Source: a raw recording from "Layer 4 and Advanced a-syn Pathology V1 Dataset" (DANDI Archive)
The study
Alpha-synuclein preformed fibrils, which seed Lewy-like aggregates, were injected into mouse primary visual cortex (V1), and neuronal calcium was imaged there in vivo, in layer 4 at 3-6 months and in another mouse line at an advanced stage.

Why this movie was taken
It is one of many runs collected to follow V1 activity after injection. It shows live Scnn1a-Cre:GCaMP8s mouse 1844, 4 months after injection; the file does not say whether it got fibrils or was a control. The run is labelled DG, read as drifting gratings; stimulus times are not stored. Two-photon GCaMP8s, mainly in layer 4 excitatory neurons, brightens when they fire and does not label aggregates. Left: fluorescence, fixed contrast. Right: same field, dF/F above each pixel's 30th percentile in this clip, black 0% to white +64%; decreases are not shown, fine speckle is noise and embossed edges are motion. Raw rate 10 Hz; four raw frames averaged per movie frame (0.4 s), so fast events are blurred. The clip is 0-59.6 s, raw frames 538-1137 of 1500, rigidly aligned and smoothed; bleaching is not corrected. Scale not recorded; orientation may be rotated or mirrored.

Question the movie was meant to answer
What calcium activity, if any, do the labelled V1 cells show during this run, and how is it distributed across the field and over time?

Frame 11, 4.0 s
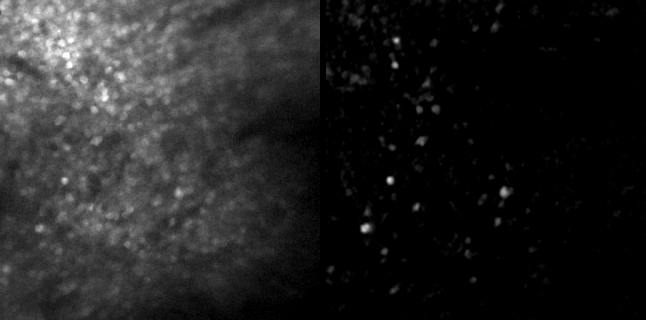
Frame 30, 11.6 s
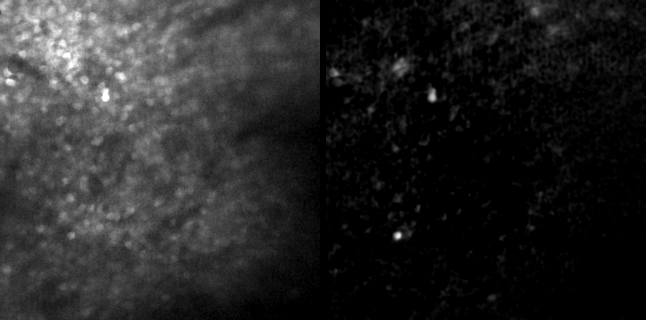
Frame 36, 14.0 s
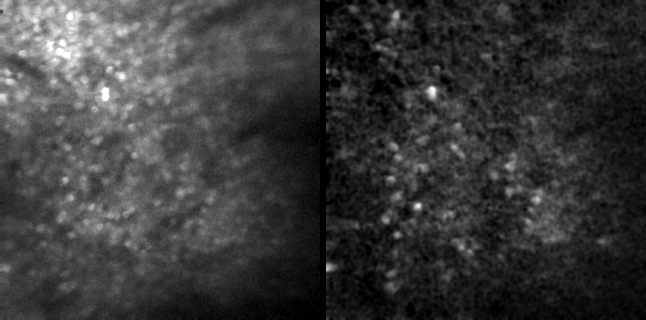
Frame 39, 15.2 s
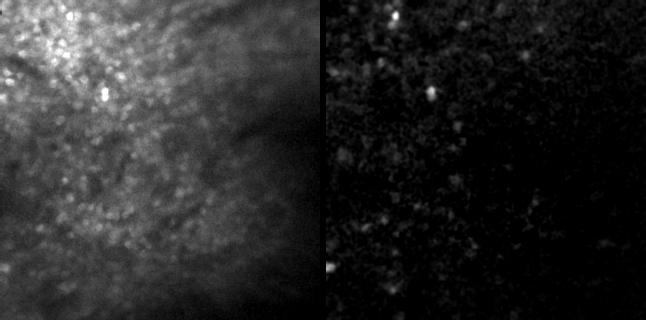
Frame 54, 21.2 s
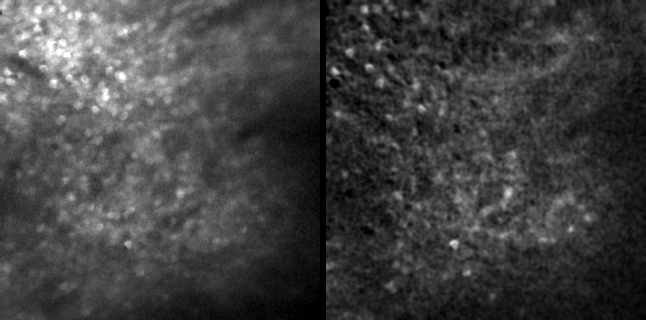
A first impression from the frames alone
The same widely separated neurons are co-active at 4.0 s and 56.0 s, with an overlapping subset at 35.6 s. Frames: matched by eye between panels, the stacked dense-region pair and the distant soma are all bright at 4.0 s and again at 56.0 s. At 35.6 s the distant soma is bright with the edge soma, and those two are together again at 56.0 s. The edge soma is the cell the notes record as saturating near 36 and 55.6 s. Intervals of about 32, 20 and 52 s are each close to whole multiples of the roughly 4 s shared rhythm. The notes describe single cells returning and neighbours trading places, not a distributed set returning with partly shared membership. Inference: a repeated grating direction recalling similarly tuned cells is the ordinary explanation. A spontaneously replayed ensemble would be less ordinary. With about a dozen cells active at once, chance overlap is possible, and I matched positions by eye.

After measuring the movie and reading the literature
Same few neurons brighten together twice, cause unknown
Three separated mouse visual-cortex neurons brighten together near the start and again near the end of the minute, more closely than random timing gives, but hundreds of other trios in this busy field match them and the wider active group does not measurably return, so an ordinary shared response is likelier than a special replayed group.

What could not be tested comes first: stimulus times are absent, only 60 s of the 150 s run was available, the same mouse's spontaneous run was not available, and the cells could not be followed into its other sessions. The cause is therefore untested. The set-level recurrence test could be run and came out against a returning ensemble.

The cells are real. Three of 195 measured regions, a close pair in the dense corner and one distant neuron, are jointly active at 1.6-5.2 and 55.6-58.0 s; the distant neuron and an edge neuron are jointly active three times, near 36, 45 and 56 s. Peaks repeat within a few pixels. The intervals listed by the reader are a selection, since the ~45 s episode was missed and each cell is also active alone, in 21-30% of frames. A stricter window rule drops one member at each comparison.

Is it more than chance? For the trio, yes, as a post hoc test: 17 joint frames, shift p 0.0002; for the distant-edge pair, no, p 0.09. Trios in the field are correlated more than in shifted fields, and those sharing two or more bins exceed a null that keeps activity levels (23,230 vs 18,615 and 35,102 vs 25,868), although long transients may inflate that count. This goes against pure coincidence. But about 700 of 1.22 million trios have as much joint time, so an eye would find one. The broader set does not return: 8 cells shared against 5.5 expected between 4.0 and 56 s, 2 against 4.8 and 3 against 2.4 for the other comparisons, and population similarity is near zero or negative.

The simplest account (inference) is shared drive, probably similar grating tuning. A 4 s rhythm appears in five of five gratings movies; in the one spontaneous movie permutation finds none, though a circular-shift test was positive. Layer 4 cells mostly respond to gratings with broad tuning (PMC7092962), and tuning is mixed beyond short distances (PMC4974656).

Processing: the clip is an excerpt, four-frame averaging blurs events and can make near-coincident activity look simultaneous, clipping flattens the pair, and dF/F display whitens peaks. These could blur exact timing but not create soma-sized transients seconds long at fixed positions; motion and neuropil do not explain them. Excerpting could hide further episodes with different membership.

Recurring V1 ensembles are already described (PMC8376248). What is left is one small example in a layer-4-targeted line. Nothing bears on alpha-synuclein. Observation confirmed, cause undetermined, low interest.

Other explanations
A. Repeated grating direction recalling similarly tuned cells (about 60%, inside the ordinary account). For: 4 s pacing in 5 of 5 gratings movies; trio correlations above shifts. Against: no population similarity between epochs (0.03, -0.21, -0.20); cells also fire apart; no log.
B. Chance overlap plus selection (about 25%, inside the ordinary account). For: set overlap at chance, hundreds of matching trios. Against: trio excess and shift p above.
C. Arousal, running or other state (about 10%). For: 47 of 195 cells high at 4.0 s. Against: pair correlations survive regressing population mean and global signal; no behaviour file.
D. Stimulus-independent replayed ensemble (about 3%). For: trio excess over null. Against: no set-level return; paced run.
E. Motion, neuropil or processing artefact (about 2%). Against: soma-sized spots, neuropil factors 0 to 1 and motion regressors leave the main correlations. Ab-C, 0.22 without neuropil subtraction, falls to 0.03, so that pair was neuropil.

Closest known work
Nearest: PMC8376248 (opened, passages), Long-term stability of cortical ensembles. Same: recurring co-active V1 groups, spontaneous and grating-evoked, two-photon. Differs: layer 2/3, long sessions, one grating direction, no synuclein. Left as new here: only that an instance is seen in a layer-4-targeted line, in 3-4 cells, which is too little to claim.
PMC7092962 (opened, passages): about 90% of mouse V1 layer 4 cells respond to gratings, broad tuning. Differs: no recurring sets.
PMC4974656 (opened, passages): tuning similarity declines with distance, length constant about 38 um. Differs: pyramidal tuning, not co-activity in time.
PMC8643497 (opened, passages): PFF mice, S1 layer 2/3, correlations raised during whisking. Differs: area, layer, controls.
PMC6971207 (opened, passages): layer 4 Scnn1a-Cre V1 imaging; recurring sets not in the passages read.
PMC11015011 (not opened; abstract): visually evoked V1 ensembles.

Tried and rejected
1. A sharp 30.0 s recurrence lag in all six movies: rejected; 30 s is half the clip, where the circular-shift statistic is invariant. Raw similarity there is not raised (-0.043).
2. Set overlap 4.0 vs 56 s, circular-shift p 0.0005: not accepted alone, because it ignores how many cells are active at each time; conditioned on that, p 0.15.
3. My first draft said this movie has no excess recurrence. Corrected: the variance of set overlap is not above the activity-preserving null (p 0.23, 0.25) and triple sharing summed over bin pairs is below it (p 0.98, 1.00), but the trio count is above it. Frame-level shared-cell variance was also above circular shifts (3.07 vs 1.17-1.57); I did not rerun that exact matrix under the stricter null, and the two use different binning.
4. Frame-similarity top values exceed shift nulls (p 0.01), but the top pairs are mostly 4 s apart, i.e. neighbouring responses.
5. A ~40 s cycle was not consistent across movies.
6. Panel registration gave a meaningless shift and was discarded.
Not runnable: stimulus alignment, full 1500-frame recurrence, same mouse spontaneous run, control versus fibril comparison. The automatic regions exclude saturated sites, and the four cells were added by hand in part.
Positive control: the set-overlap measure detects excess in other3 and other5 (p 0.01-0.03).

